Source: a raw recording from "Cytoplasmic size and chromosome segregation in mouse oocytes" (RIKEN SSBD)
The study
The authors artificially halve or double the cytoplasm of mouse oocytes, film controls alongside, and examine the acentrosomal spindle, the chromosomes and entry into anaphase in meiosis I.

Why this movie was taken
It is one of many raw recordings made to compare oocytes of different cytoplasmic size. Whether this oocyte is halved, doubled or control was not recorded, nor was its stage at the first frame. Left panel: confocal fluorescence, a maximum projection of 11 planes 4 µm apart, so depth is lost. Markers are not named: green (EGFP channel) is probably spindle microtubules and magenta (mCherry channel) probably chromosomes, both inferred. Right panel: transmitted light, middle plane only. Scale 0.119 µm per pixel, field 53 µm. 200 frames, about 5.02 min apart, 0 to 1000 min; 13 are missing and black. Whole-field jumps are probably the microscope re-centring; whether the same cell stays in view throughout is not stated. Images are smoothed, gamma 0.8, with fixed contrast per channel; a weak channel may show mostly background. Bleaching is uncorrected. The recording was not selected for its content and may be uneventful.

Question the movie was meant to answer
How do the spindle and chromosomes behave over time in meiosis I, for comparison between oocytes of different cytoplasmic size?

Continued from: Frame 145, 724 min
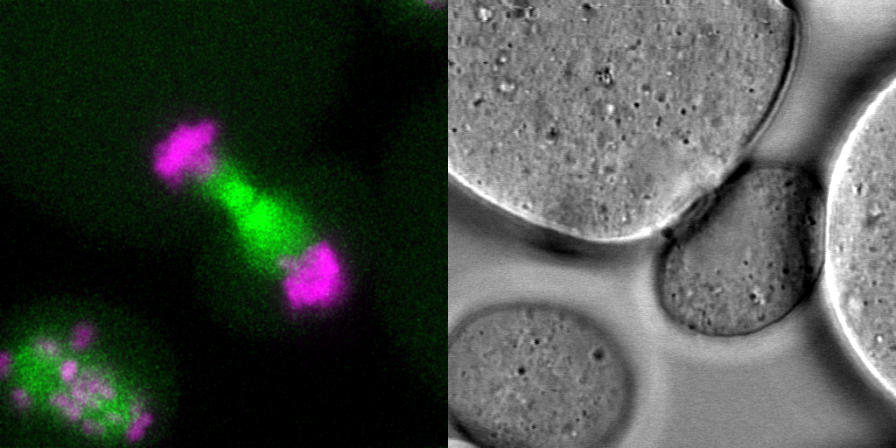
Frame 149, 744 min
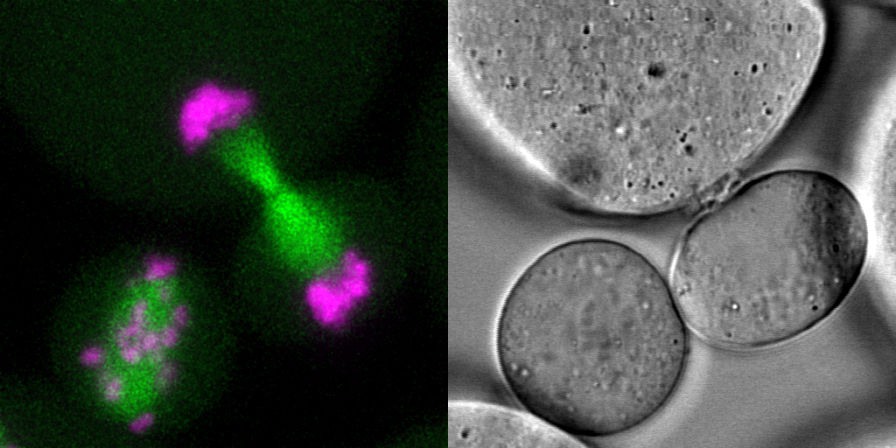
The followed oocyte is still in telophase I, and its microtubule bridge has started to change again, lengthening and thinning. The chromosome sets move steadily from about 21 to 26 µm apart while the waist narrows from 3–4 to about 2 µm, so the earlier halt in separation was either a pause or a tilted view. Renewed antiparallel sliding and furrow closure could explain both, as could the rolling pair coming level with the imaging plane. The polar body also loses its flattened face and becomes more oval, so its changing position may be stretching the bridge.

The midzone dims, especially on the oocyte side, consistent with microtubule disassembly, but signal still crosses the neck, so abscission is not shown. Both chromosome sets stay condensed and open into lobed arcs facing the midzone. The arc in the polar body now develops over several frames, so it looks more real than at 719 min.

The small cell's spindle-like structure rotates without forming a plate; its chromosomes remain partly clustered, with others at its ends and edges.

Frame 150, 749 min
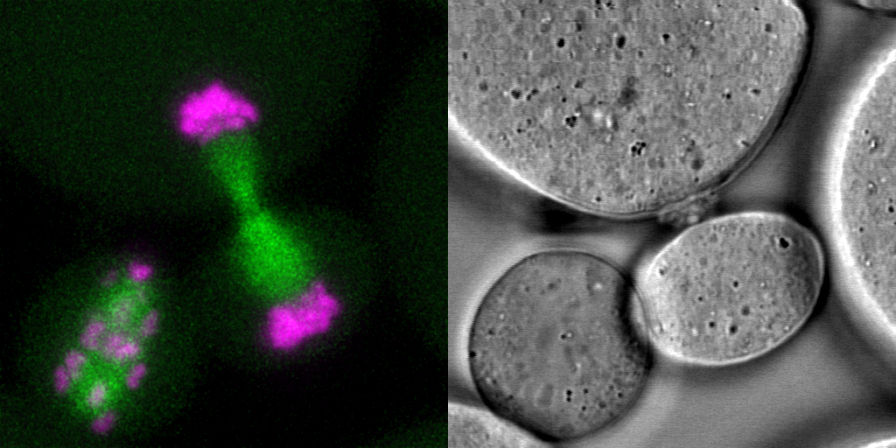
The followed oocyte stays in late telophase I, and its polar body pivots on the microtubule bridge instead of separating further. The chromosome sets are 26–27 µm apart, against 26 µm before, and the waist stays near 2 µm, so neither spindle elongation nor furrow closure is measurably advancing. The bridge's axis swings by roughly 13° as the polar body shifts and presses against or overlaps the small cell, which favours rolling and crowding over active spindle movement.

Midzone microtubules dim further, most visibly in the polar body's cone, consistent with gradual disassembly, although the focal depth has also shifted. Signal still crosses the neck, so abscission is not shown.

Both chromosome sets now look like compact, lobed bars; the arcs I thought more real at 744 min were therefore probably views of tilted plates. They remain condensed, with no sign of nuclear reformation.

The small cell's chromosomes stay scattered along its elongated microtubule mass without a plate.

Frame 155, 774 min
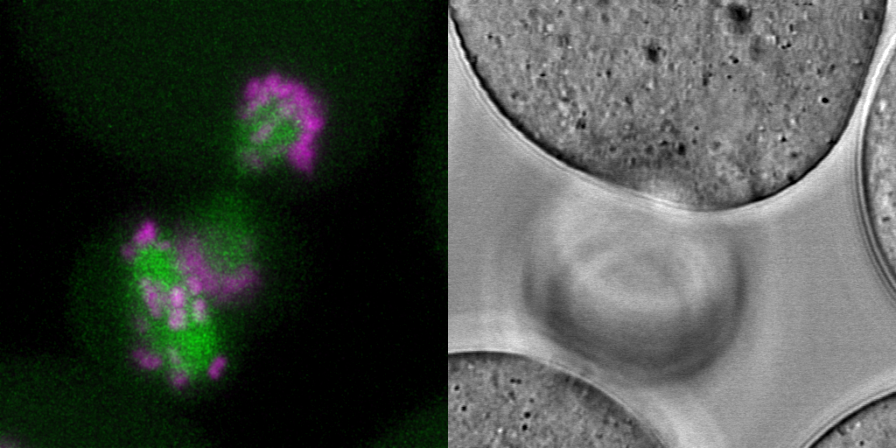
The followed oocyte has probably begun leaving telophase I and building its meiosis II spindle. From 759 min its chromosomes bend from a compact bar into an arc, and by 769–774 min they form an irregular horseshoe roughly 9–10 µm across, with microtubules and paler chromatin inside. This mirrors the neighbour's transition, suggesting that CDK1 is rising again and that chromosomes are nucleating microtubules without an interphase. Turning the plate toward the viewer over leftover midzone could contribute, but the steady opening means the arcs I attributed to tilt at 749 min may have been early reorganisation.

The midzone dims and thins to a point by 769 min, and no clear bridge is visible at 774 min. However, the polar body is rolling out of the sampled depth, so abscission remains unproven; the apparent set spacing falling from 26 to 19 µm likewise reflects tilt, not chromosomes returning.

The small cell's spindle-like structure looks more bipolar, with several chromosomes between two microtubule lobes, but others remain at its ends.

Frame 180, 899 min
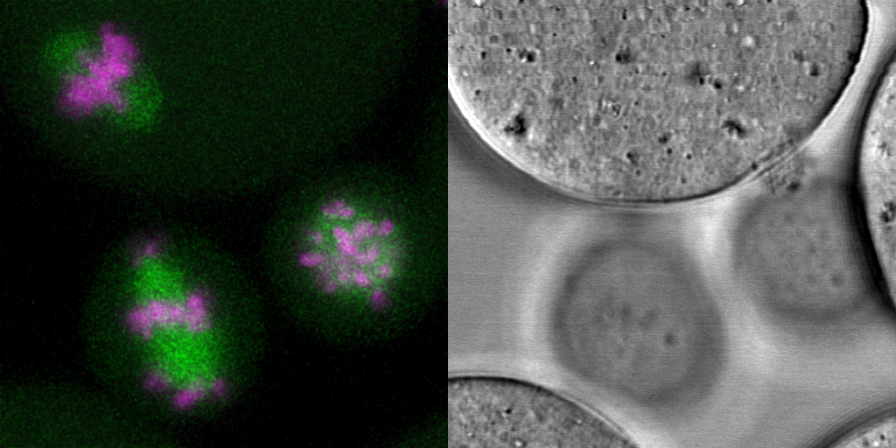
The followed oocyte has built a bipolar meiosis II spindle and is gathering its chromosomes at the equator. The horseshoe at 774 min becomes scattered chromosomes on an elongated microtubule mass by 794 min, which supports early spindle assembly over leftover midzone. By 844 min microtubules flank the chromosomes on two sides. After a nearly end-on view at 859 min, side views at 879 and 899 min show the same arrangement around a chromosome band about 10–11 µm long, on a spindle about 15 µm long. Alignment is still loose. Mouse oocytes normally arrest at metaphase II, held by Emi2 inhibiting APC/C.

A roughly 22 µm cell, probably the followed oocyte's polar body, lies well along the surface from the spindle by 804–834 min. No microtubule bridge is visible, so abscission is now likely. Its chromosomes separate into many bodies around their own microtubules; their spread at 899 min may be an end-on view.

The small cell already has chromosomes both centrally and at both poles by 809 min. Its central band sharpens by 879–899 min, but the polar chromosomes persist, so congression remains incomplete.

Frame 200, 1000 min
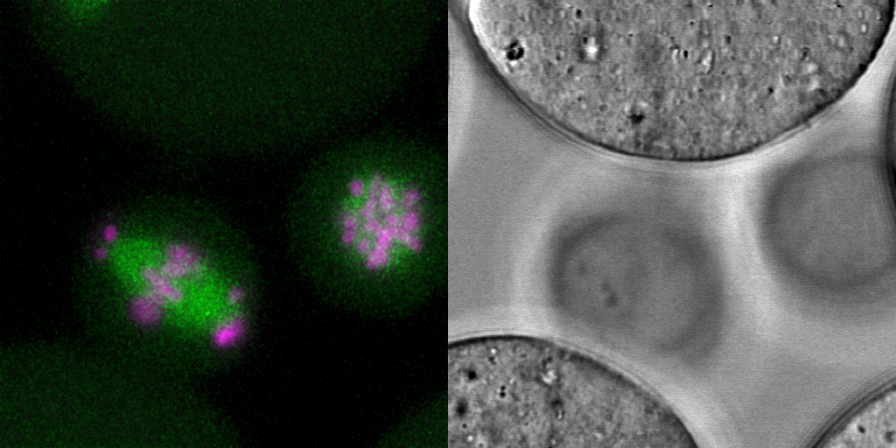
The followed oocyte has settled into a metaphase II-like state. By 950 and 985 min its chromosomes form a tighter plate, roughly 10–11 µm long, between two microtubule halves of a spindle about 15–16 µm long. The broader band at 965 min is probably tilt. No anaphase appears through 990 min, consistent with Emi2-dependent arrest, though this brief hold cannot prove it. By 1000 min only a spindle edge remains in view, so its final chromosome state is unseen.

The probable polar body of this oocyte has also built a bipolar spindle. At 955 and 965 min side views show a central plate with chromosomes left near both poles, which supports reading the round spreads at 899, 985 and 1000 min as end-on plates.

The other small cell keeps its central chromosomes and both polar groups for the whole interval, so congression has stalled. Faulty attachment or weak chromosome-arm pushing could explain this. These small cells can therefore assemble spindles without aligning every chromosome, but inherited contents may matter as well as volume.

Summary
A mouse oocyte builds its meiotic spindle without centrosomes, using MTOCs and its chromosomes, and then divides very unequally. This oocyte began with an intact germinal vesicle (0–15 min) and had probably broken it down by 20 min. Condensed bivalents surrounded a growing microtubule mass by 85–126 min, and the spindle was bipolar by 166 min. Most bivalents were in a plate at 417 min and again at 573–658 min, with a small body off it in most side views. Separation came only at 678 min, presumably when APC/C activated separase.

The sets moved from 12 to about 20 µm apart by 693 min, as the cortex bulged into a polar body (678–688 min). A furrow was clear by 698 min, and a thin microtubule bridge persisted until about 769 min. The chromosomes stayed condensed and, without visible nuclear reformation, organised a meiosis II spindle from about 769 min, with a plate at 950–990 min, consistent with metaphase II arrest. A neighbour divided at least 100 min earlier. This account assumes the same oocyte was followed through the field shifts.

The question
The movie answers the question partly. It shows the sequence and timing well for one oocyte: assembly (85–166 min), alignment (417, 573–658 min), anaphase (678–698 min) and passage to meiosis II (769–990 min). The metaphase I spindle was about 20 µm long with a roughly 13–14 µm plate, and anaphase came about 11 h after probable germinal vesicle breakdown. A small body lay poleward at 417–437, 482–503 and 578–678 min, but projection hides depth and end-on views hide alignment.

It cannot by itself show an effect of cytoplasmic size. The oocyte's treatment is unrecorded, and its roughly 53 µm diameter only hints at halving. The comparison needs many oocytes of known volume.

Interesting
First, small cells that are probably polar bodies built spindles (714–1000 min). One kept chromosomes at both poles from about 809 min, so its congression stalled. Faulty attachments or weak chromosome-arm pushing could explain this. I am confident of the pattern, less so of the cell's identity. Kinetochore and Mad2 labelling, with cold-stable microtubules, would test it.

Second, a small chromatin body stayed off the plate on one side from 578 min until anaphase at 678 min. It may have prolonged the checkpoint, since a single bivalent can do so in half-volume oocytes [PMC3220673], but it did not block anaphase, and rare misaligned bivalents are reported to be tolerated [PMC3898714]. I am confident that the body is real, but not of what it is: it carries well under half the signal of a typical bivalent. Kinetochore tracking with Mad2 imaging, then chromosome counts at metaphase II, would settle it.

Third, spindle length may follow cytoplasmic size while anaphase timing does not. The spindle here is about 20 µm long. In three other recordings it is 21–23 µm in two oocytes of 53–56 µm, and about 27 µm in one of roughly 75 µm. Anaphase began at about 417 and 563 min in the two small ones and 428 min in the large one, against 678 min here. With four cells, unrecorded treatments and spindle tilt, confidence is low. Measuring volume and three-dimensional spindle length in many halved, control and doubled oocytes would test it.

